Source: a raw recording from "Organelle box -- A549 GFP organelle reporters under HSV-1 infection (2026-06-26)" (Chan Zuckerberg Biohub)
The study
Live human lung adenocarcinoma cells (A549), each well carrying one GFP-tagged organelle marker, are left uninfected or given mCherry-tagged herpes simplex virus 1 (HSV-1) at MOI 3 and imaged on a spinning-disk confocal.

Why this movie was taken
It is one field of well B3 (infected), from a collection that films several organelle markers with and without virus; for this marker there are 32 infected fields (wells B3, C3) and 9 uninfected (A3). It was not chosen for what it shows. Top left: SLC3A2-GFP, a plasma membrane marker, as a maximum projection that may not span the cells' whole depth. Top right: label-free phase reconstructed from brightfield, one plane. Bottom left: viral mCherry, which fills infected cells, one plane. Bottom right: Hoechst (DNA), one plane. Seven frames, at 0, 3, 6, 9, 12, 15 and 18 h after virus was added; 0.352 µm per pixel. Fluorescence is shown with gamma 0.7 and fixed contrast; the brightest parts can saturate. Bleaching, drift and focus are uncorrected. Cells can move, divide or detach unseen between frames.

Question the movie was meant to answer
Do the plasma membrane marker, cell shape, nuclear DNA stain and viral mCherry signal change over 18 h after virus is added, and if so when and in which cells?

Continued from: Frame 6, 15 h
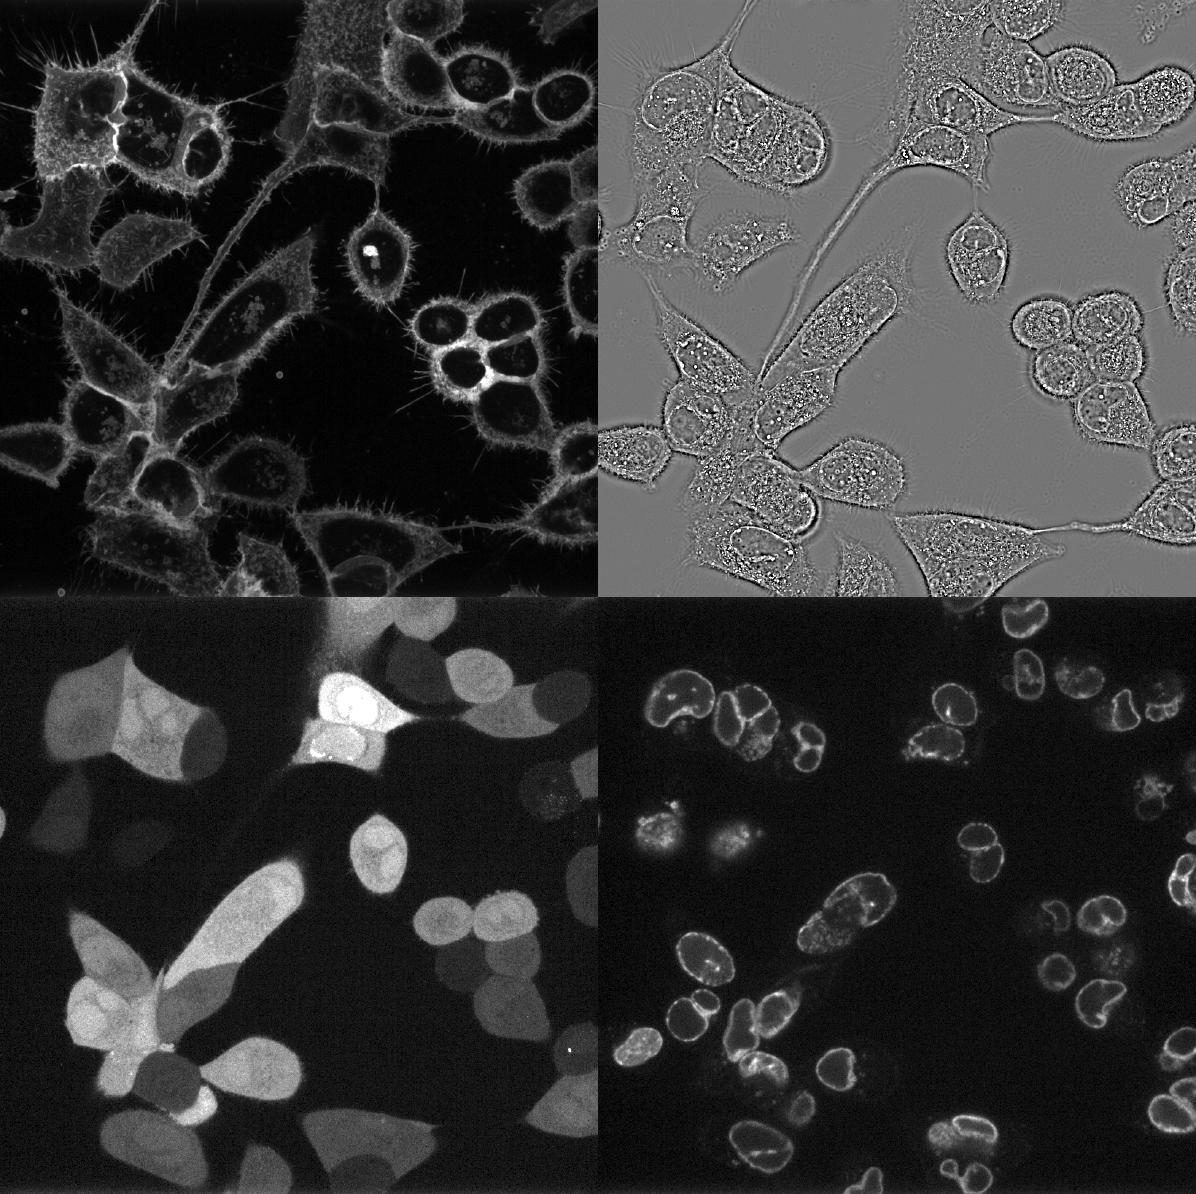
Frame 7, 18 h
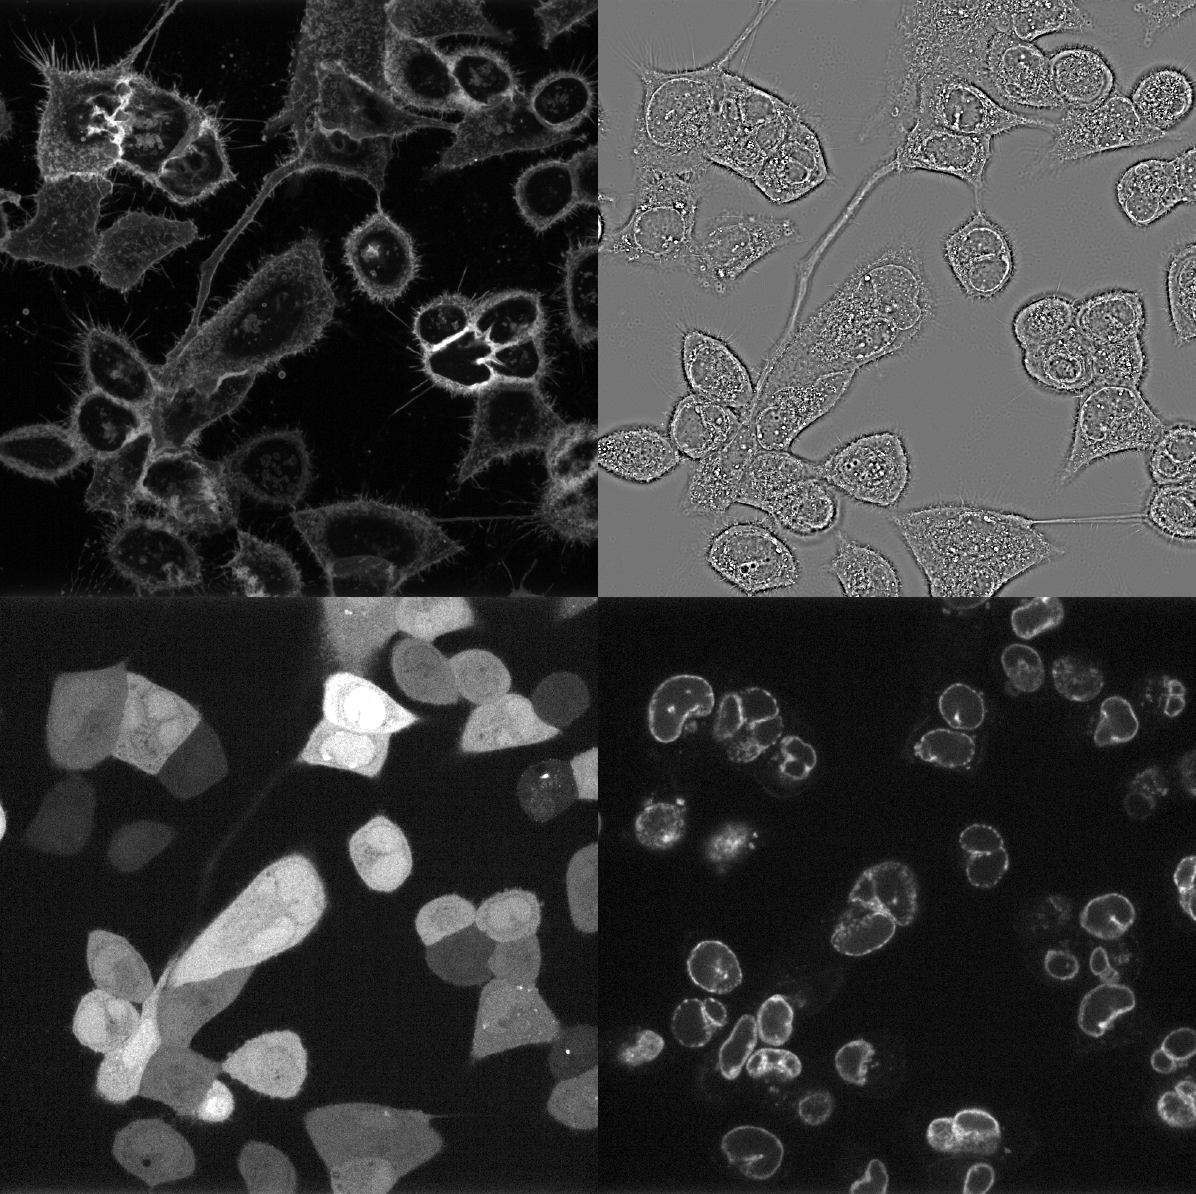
Infection keeps advancing in the late cells while contacts between infected cells are remodelled. In the upper-right group, a previously dim cell gains clear mCherry and its neighbour brightens strongly. Of the two flat upper-left cells, the one positive since 9 h now shows a partial chromatin rim, probably replication-compartment growth, though sharper focus may contribute; the one that turned positive at 15 h brightens but still has no clear rim. The left-edge cell remains negative with textured chromatin.

SLC3A2 forms thick, branching bands at the contact beside the multinucleate outline and within the right-hand cluster. Folded, interdigitating membranes could produce this, as could local SLC3A2 accumulation. mCherry still differs sharply across the upper-left contact, so these cells remain unfused.

The cluster's lowest cell spreads further and gains mCherry puncta, possibly viral protein assemblies or endosomes, whereas the lower-left spread cell rounds up. The drop-shaped cell's SLC3A2 patch has dimmed, so it was a passing structure or left the projection. The lower-left "sliver" now appears as a small rounded cell with a nucleus, favouring overlap over loss.

By 18 h most cells remain attached with SLC3A2 still at their surface, but outside these bands it is weaker: margins are about a quarter dimmer than at 9 h, although cell cover has hardly changed. Uninfected fields show no such fall, so SLC3A2 loss from the surface or reduced synthesis is probable.

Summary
These A549 cells pass from a patchy sheet to a contracted, infected population in which SLC3A2, an amino acid transporter partner, still marks the surface but grows dimmer. At 0 h they are mostly flat and joined. By 3 h contacts narrow and edges withdraw, leaving SLC3A2-lined strands, when only one cell has mCherry, at the detection limit. At 6 h five cells clearly express mCherry, and their Hoechst DNA forms rims around darker interiors, as known when HSV-1 replication compartments displace host chromatin (PMC6832731). By 9 h over a dozen cells express it while the sheet breaks into clusters, and at 12 h mCherry becomes strongest in the nuclei of the brightest cells. By 15 h nearly every cell in view is at least faintly positive, and some contracted cells have spread again. At 18 h late cells keep brightening, rims are widespread and most cells remain attached. The staggered onset probably reflects differences in virus dose, entry time or cell state, or some secondary spread.

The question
Largely answered. Viral mCherry clearly changes: absent at 0 h, barely detectable in one cell at 3 h, clear in five at 6 h, then in nearly all by 15 h, though one cell at the left edge stays negative. Nuclear DNA clearly changes, with rims in the clearly mCherry-positive cells at 6 h and in most in-focus nuclei by 15–18 h; a few rimmed nuclei at 6 h had very little mCherry. Cell shape changes from 3 h, ahead of mCherry in most cells: cover falls from about nine-tenths of the field to half by 9 h, and some cells spread again at 15–18 h. SLC3A2 stays at margins but dims late, by about a quarter from 9 to 18 h; the projection prevents an exact amount. Two uninfected fields gained no mCherry, formed no such rims, spread to near confluence and kept their SLC3A2, while two more infected fields contracted and dimmed like this one. All these changes therefore go with infection, although one control well cannot separate viral replication from other effects of adding virus. In other work HSV-1 removes selected proteins, including some solute carriers, from the surface (PMC7539533); whether SLC3A2 is one is not shown here.

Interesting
1. Several outlines hold two or more closely packed nuclei, including the multinucleate outline and drop-shaped cell (9–18 h) and the long lower-left cell (15–18 h). The drop-shaped cell and part of the multinucleate outline already had lobed or paired nuclei at 3 h, before they had mCherry, so failed division or lobing explains some. The outline's third nucleus seems to come from a separately bordered neighbour at 6 h, so fusion or overlap remains possible there. Confidence is high that the profiles cluster, low on cause. Frequent imaging with mixed cytoplasmic labels, and a virus lacking glycoprotein B, would test fusion.

2. SLC3A2 thickens into branching bands at contacts between infected cells at 18 h, beside the multinucleate outline and within the right-hand cluster, while other margins dim. Membranes may be interdigitating, or SLC3A2 accumulating. Confidence is moderate; z-stacks with a second membrane marker, or electron microscopy, would decide.

3. SLC3A2 puncta cluster inside the dark centres of many cells at 12–18 h. They could be endosomes or fragmented Golgi carrying SLC3A2, or patches of upper or lower membrane caught by the projection. If endosomal, they could link to the surface dimming. Confidence is low to moderate; z-stacks with Golgi and endosome markers, plus surface antibody labelling without permeabilisation, compared with uninfected cells, would test this.

